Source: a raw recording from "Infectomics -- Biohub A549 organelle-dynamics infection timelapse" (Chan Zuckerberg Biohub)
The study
Live A549 human lung adenocarcinoma cells carrying fluorescent reporters were filmed by light-sheet fluorescence and label-free imaging in three conditions: uninfected, dengue virus (MOI 5) and Zika virus (MOI 5), with 81 fields each for this marker. The collection records cell and organelle dynamics during infection.

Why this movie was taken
It is one of the Zika virus fields, not chosen for what it shows, and may be uneventful. Left panel: fluorescence, green = CAAX-mScarlet (plasma membrane), magenta = H2B-IFP (nucleus). Right panel: label-free phase of the same field, one plane. No channel reports which cells are infected. There are 11 frames, 120 min apart, from 5 h to 25 h after infection (taking the archive's 'hours post perturbation' as the first frame); 0.260 µm per pixel. Fluorescence is the archive's projection, which may not span the cells' whole depth, shown at fixed contrast with gamma 0.7; the brightest parts can saturate. Bleaching, drift and focus are uncorrected. With 2 h between frames, fast events are missed and cells may be hard to follow. Other fields of this well may show the same cells.

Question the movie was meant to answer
In a culture exposed to Zika virus, do cell shape, plasma membrane, nuclei, cell number or phase texture change between 5 and 25 h, and if so how and when?

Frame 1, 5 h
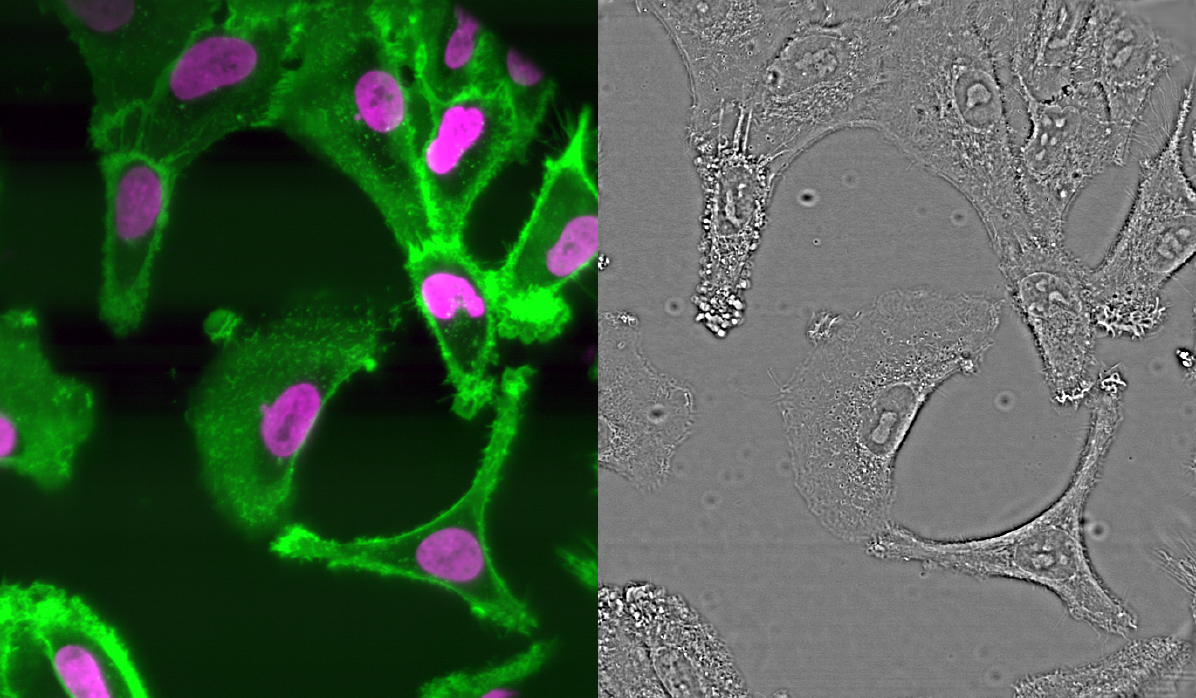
These A549 cells are lung adenocarcinoma epithelial cells that adhere, crawl and divide, here at a density leaving open substrate between them. CAAX-mScarlet is held in the plasma membrane by its lipid anchor, so it outlines edges, ruffles and microvillus-like projections, while H2B-IFP marks chromatin. Zika virus enters by endocytosis and copies its RNA on remodelled ER membranes beside the nucleus. From other work, at 5 h replication is probably just starting, and cell rounding or death, if it comes, usually follows much later. Neither marker reports infection, so the film can reveal only its consequences, and any change could also be ordinary migration or division.

The cells now look well spread and motile. One carries a broad, fan-shaped lamella with its nucleus against a smooth concave rear, the layout of a polarised crawling cell; another is stretched between three arms with ruffled tips. Above, neighbours press together in a loose sheet. Nuclei are in interphase with visible nucleoli, and none shows condensed mitotic chromosomes. One is deeply notched around membrane puncta, possibly the Golgi–endosome region, and two have small chromatin buds, which are common in aneuploid cancer lines. Differing H2B brightness probably reflects reporter expression. I see no large vacuoles or clear death, though one narrow cell has a beaded, bleb-like border worth following.

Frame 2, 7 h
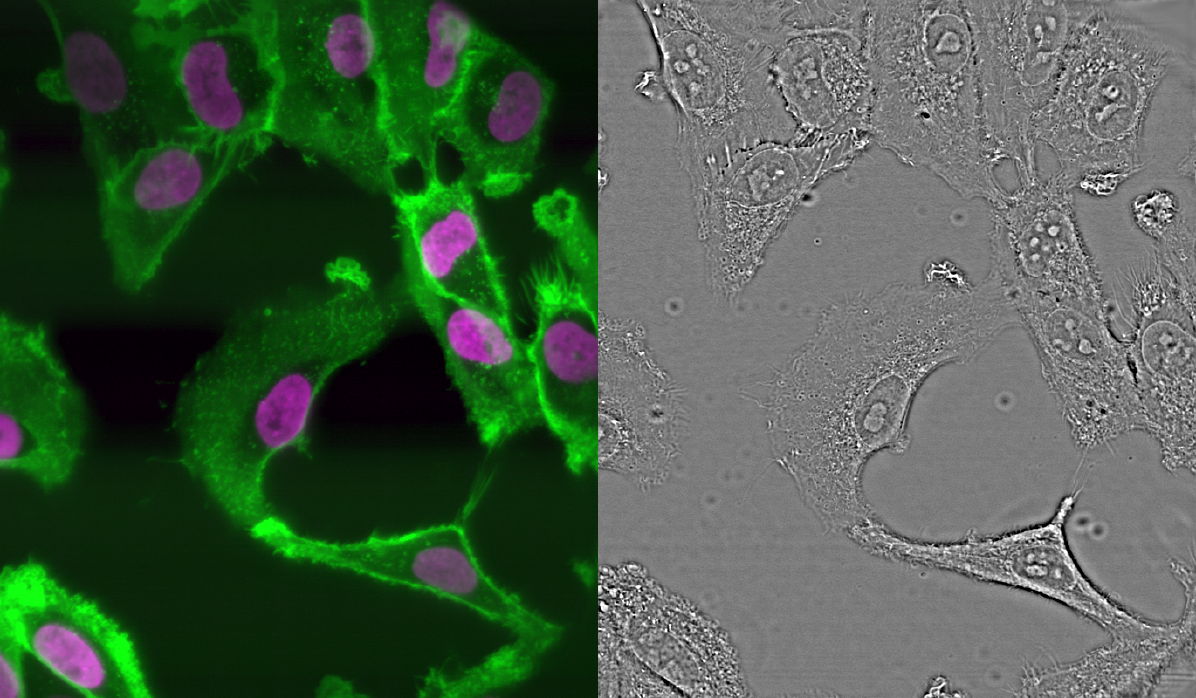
The cells are mainly migrating and changing contacts, as motile epithelial cells do, with no sign of virus-induced collapse. In the loose upper group, the cell with the brightest H2B at 5 h has probably crawled about 27 µm toward the formerly notched-nucleus cell. The two now lie tightly end to end, nuclei about 26 µm apart, leaving small gaps and thin tethers behind. Both nuclei can be traced to earlier cells, so this is rearrangement rather than division.

The three-armed cell has withdrawn its upper arm, leaving fine strands that look like retraction fibres, probably because actomyosin tension overcame weakening adhesions. Another arm now meets the cell below. The fan-shaped cell has become more crescent-like, its lamella reaching the group while its nucleus barely moves, so it is reshaping more than travelling.

The beaded cell I flagged has spread into a smoother triangle, which argues against early death. Nuclei remain in interphase. The dimmer H2B in the brightest nuclei could be bleaching or depth, so I would not read it as chromatin change.

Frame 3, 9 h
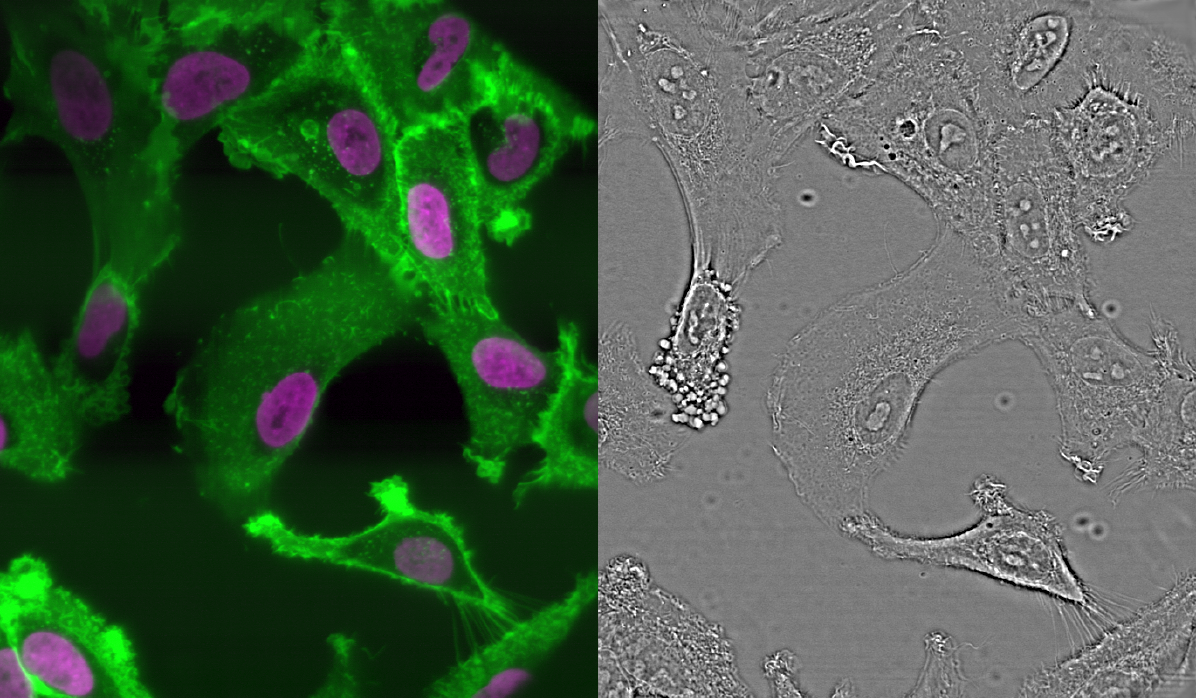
The cells are still mainly crawling and rearranging, but one now blebs strongly. This is probably the triangular cell: its nucleus has moved about 40 µm away from the sheet, and phase shows a cluster of refractile beads around its far end. CAAX-mScarlet shows a fairly flat, frilled margin there instead, so the blebs may sit above the projected depth, or the two channels caught different moments of fast, reversible blebbing. Its chromatin is not fragmented. Contractile blebbing during detachment or migration seems likelier than apoptosis, but its return weakens my earlier reassurance.

In the sheet, one cell has advanced about 25 µm behind a ruffled edge and contains a membrane-ringed vacuole, perhaps a macropinosome, since ruffles can engulf fluid. The end-to-end pair has moved apart, their nuclei going from about 26 to 42 µm, while finger-like membrane still bridges their contact. The upper nucleus has lost its notch, whereas a neighbour's has become crescent-shaped. The three-armed cell has pulled in another arm, leaving retraction fibres, and pushed out a new ruffle. I see no mitosis or distinctly viral change.

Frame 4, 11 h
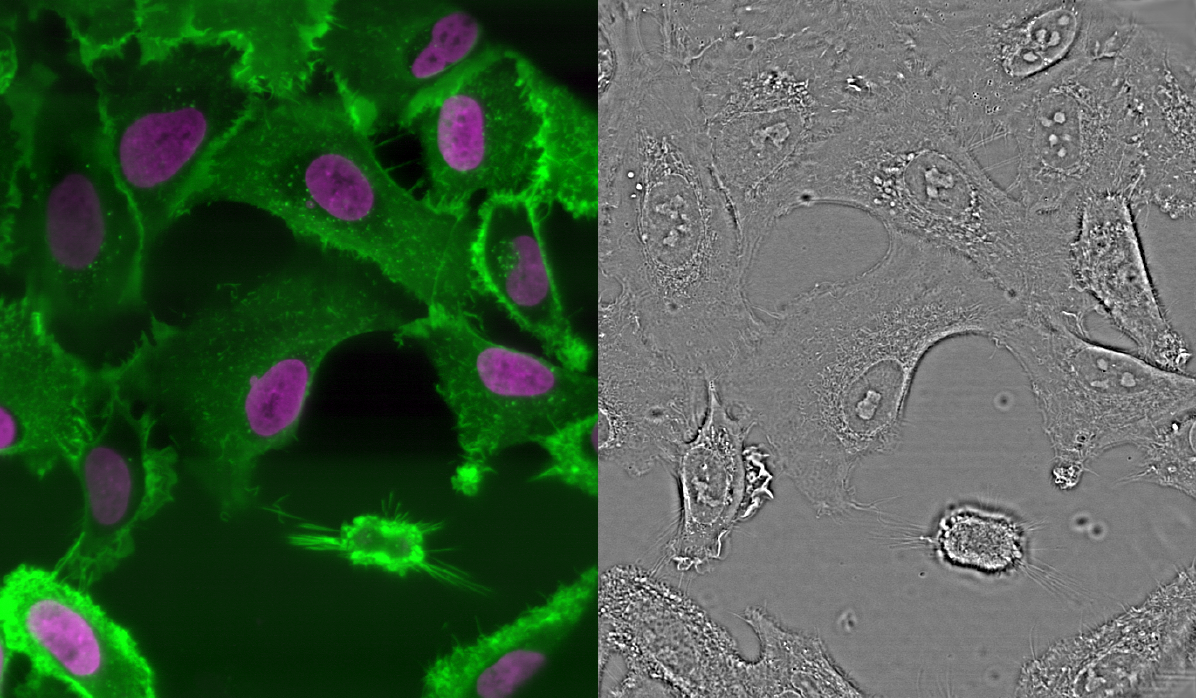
The three-armed cell has let go of most of its substrate and rounded into a compact, slightly elongated body about 20 µm across, still anchored by radiating retraction fibres. Such fibres are typical of mitotic rounding, when cortical tension rises and adhesions shrink. Its flat interphase nucleus has gone, and H2B shows only as two faint patches about 11 µm apart, each within one lobe of the body. Two poles of chromatin fit late anaphase or telophase, so division is my leading reading over detachment or death. The signal is weak, probably because most chromatin now lies above the imaged depth.

The blebbing cell has crawled another 43 µm or so away from the sheet, lost its blebs and put out ruffles, which favours reversible blebbing during migration over apoptosis. The sheet is also reorganising: the cell brightest in H2B at 5 h has probably withdrawn from its end-to-end partner, while the cell with the crescent nucleus has advanced about 33 µm, narrowed and kept membrane puncta in its nuclear notch, fitting a Golgi–endosome cluster.

Some sheet cells show more refractile perinuclear granules, possibly vesicles or a focus change; I would not call this viral.

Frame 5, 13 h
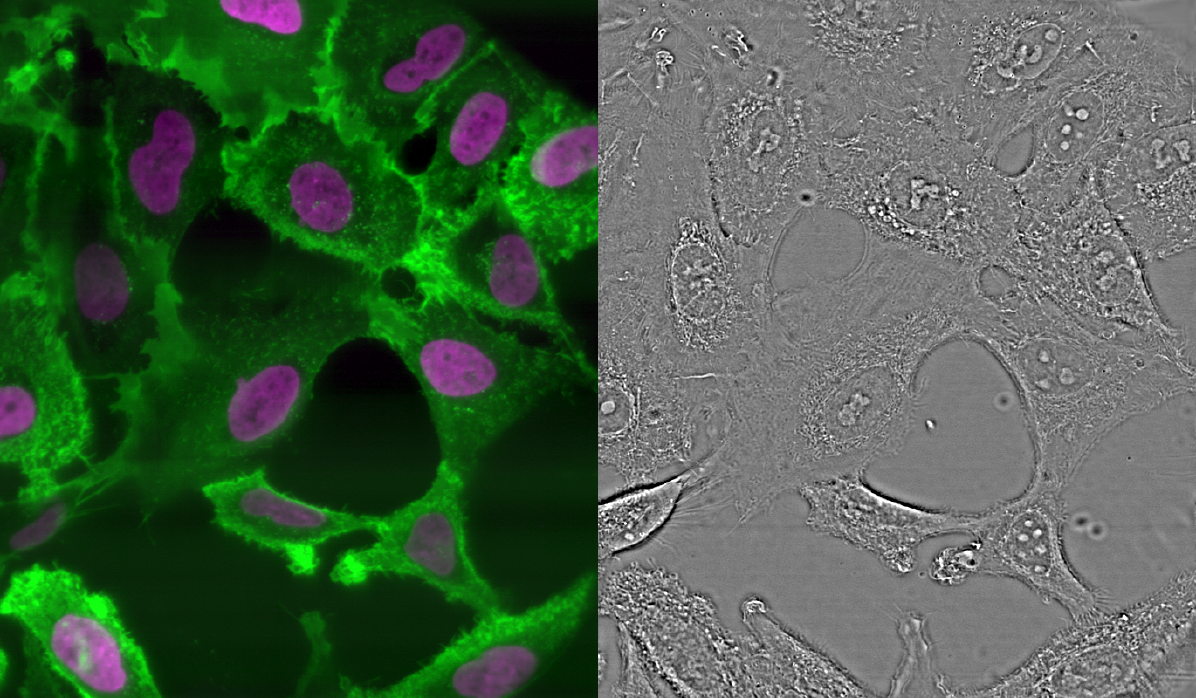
The rounded cell has almost certainly divided, confirming my leading reading over detachment or death. In its place lie two cells of similar size with matching dim H2B, joined by a thin membrane strand that could be a late intercellular bridge or simple contact. The end of cytokinesis fell between frames, and the daughters have already respread, with nuclei about 40 µm apart, and nucleoli are clear in at least one, so they are probably in early G1. The return of H2B fits chromatin having been lifted above the imaged depth. Their division shows that this lineage was not arrested, though not whether it is infected.

One daughter has joined a sheet cell that moved about 15 µm inward, so they and the fan-shaped cell nearly enclose bare substrate. The narrow crescent-nucleus cell has spread and gained contacts; its nucleus has filled out, with puncta still beside it. Two more cells with bright H2B nuclei are entering view at the sheet's margins. The former blebbing cell has probably crawled on and elongated. I see no distinctly viral change.

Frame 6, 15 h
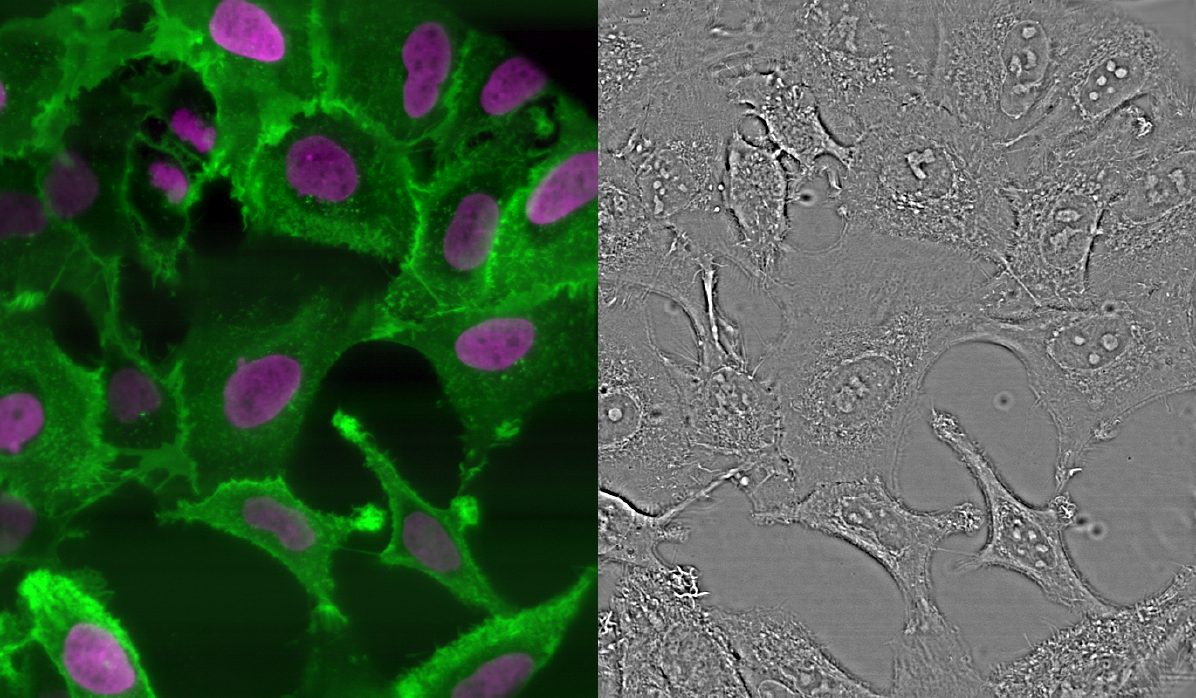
A second cell has almost certainly just divided. Where a sheet cell had a bean-shaped nucleus at 13 h, two small, dense H2B masses about 15 µm apart now lie in separate membrane outlines, and phase shows two compact, refractile bodies with frilled edges. That pairing fits telophase or very early G1, with chromatin still condensed and the daughters only starting to respread; apoptotic fragmentation would rarely give two such matched halves. Two divisions by 15 h argue against a culture-wide block of the cell cycle, though neither cell is known to be infected.

The earlier daughters are now separating as motile cells. The one that had joined the sheet has lost that contact and extends a thin, ruffle-tipped arm into the bare area; the sheet cell it touched has withdrawn about 12 µm, leaving membrane remnants. Nearby, neighbours have closed two small gaps and straightened a shared border, probably strengthening adhesion. No distinctly viral change is visible.

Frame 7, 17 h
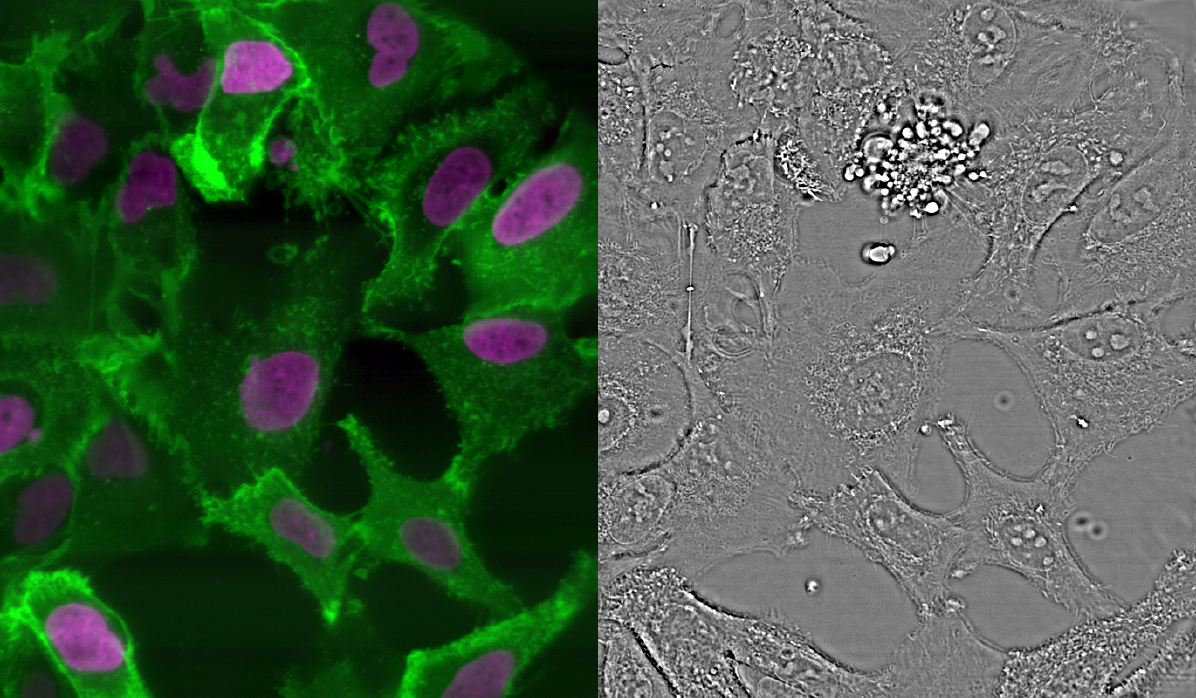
A sheet cell has died, the first clear death in this film and very probably apoptosis. It is the cell that advanced with a vacuole at 9 h and carried refractile perinuclear granules at 11–13 h, which could be early stress or coincidence. At 15 h it was flat, with an intact nucleus; now a cluster of refractile spheres about 37 µm across stands there, over frayed CAAX-mScarlet membrane. Its nucleus is gone, leaving a compact H2B sphere about 7 µm wide and a smaller fragment; the remaining chromatin may lie above the imaged depth. Caspase-driven contraction and blebbing would explain such breakup within 2 h. In other work Zika induced apoptosis in A549 cells lacking RIG-I but spared wild-type ones at low dose [PMC7349056], so without an infection marker this death could be viral or spontaneous.

A very bright-H2B cell, which entered view at 13 h, has pushed a strongly ruffled front up to the remains, probably exploiting the lost contact, while the former crescent-nucleus cell on the other side has shifted about 13 µm, partly toward them.

The newer daughters now have decondensed, lobed nuclei about 27 µm apart, supporting completed division and early G1. The older daughters have spread and touched again, so their separation was temporary.

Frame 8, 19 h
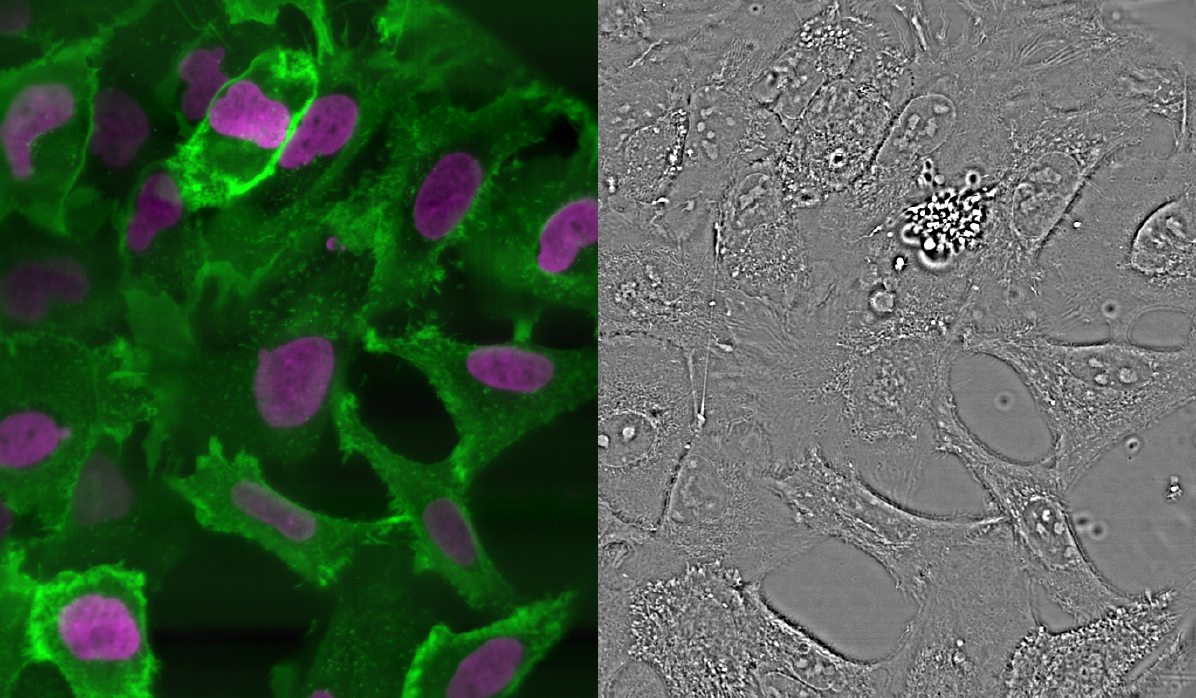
The sheet is sealing the space left by the dead cell. Bare substrate there is now covered by thin, microvillus-studded membrane, and a nucleus from the upper sheet has probably moved about 29 µm to lie beside the bright-H2B cell that approached at 17 h. This fits crawling into free space, perhaps with contraction helping. The remains have compacted from about 37 to 24 µm and shifted almost 20 µm, with only a few small H2B pieces left. Since neighbours' membrane runs across the same area, the debris may sit on top or be partly engulfed; the shift favours loose debris, but the projection cannot tell.

The bright-H2B cell has become a compact oval with a newly indented nucleus. Its ruffled front has not advanced further, so other cells seem to have supplied most of the cover.

On the far side, a bright-nucleus cell has withdrawn about 11 µm, opening a gap spanned by a membrane tether. The older daughters have separated again, nuclei going from about 34 to 46 µm, still linked by a stretched arm. I see no second death, mitosis or distinctly viral change, so spreading virus-induced killing is not evident here.

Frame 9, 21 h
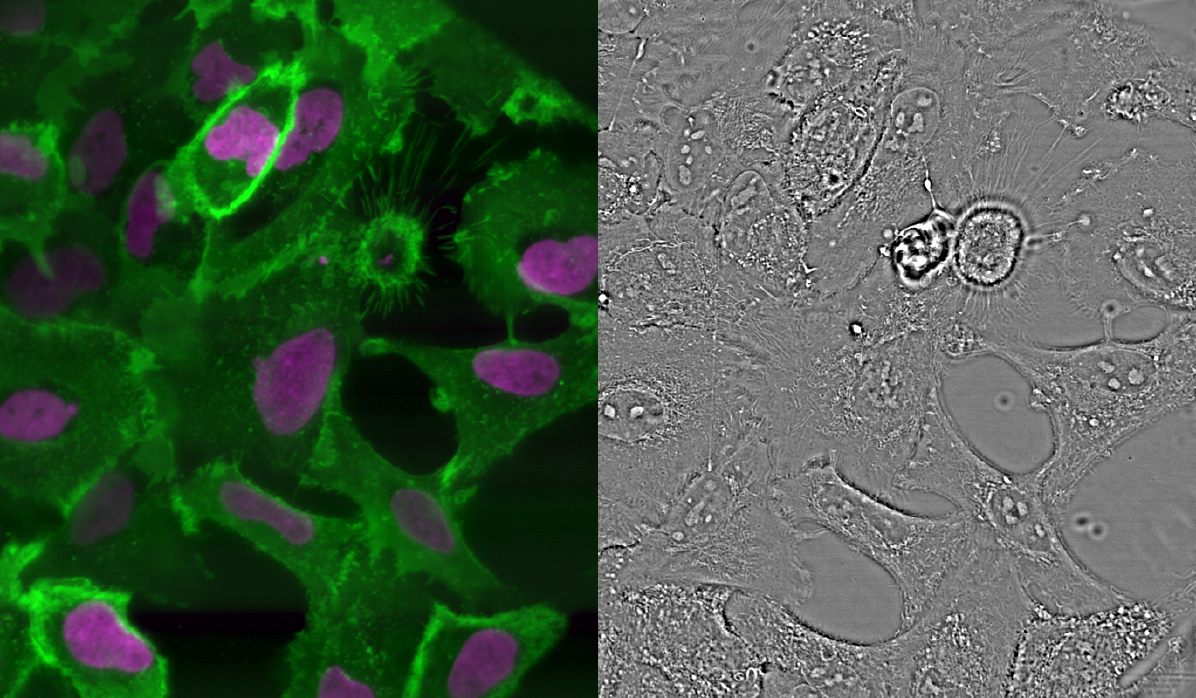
A spread cell beside the dead cell's remains has rounded up, most likely entering the film's third division. It is probably the former crescent-nucleus cell, whose nucleus filled out and grew after 11 h, as expected of a cell approaching mitosis. At 19 h it was flat with an oval interphase nucleus; now it is a compact body about 17 µm across, with a smooth phase outline and radiating retraction fibres that mark its former footprint. Only a faint H2B patch remains, much as in the cell that rounded at 11 h and then divided, probably because the chromatin has again risen above the imaged depth. Without clearly visible chromosomes, early death remains possible, but its unblebbed edge argues against the breakup seen at 17 h.

Its withdrawal has reopened substrate toward the neighbour on its far side, so the cover I described at 19 h depended partly on this cell. The apoptotic remains have compacted further, to about 14 µm, with small membrane-ringed vesicles nearby. The oval bright-H2B cell has withdrawn its ruffled front, and its nucleus is more lobed. I see no distinctly viral change.

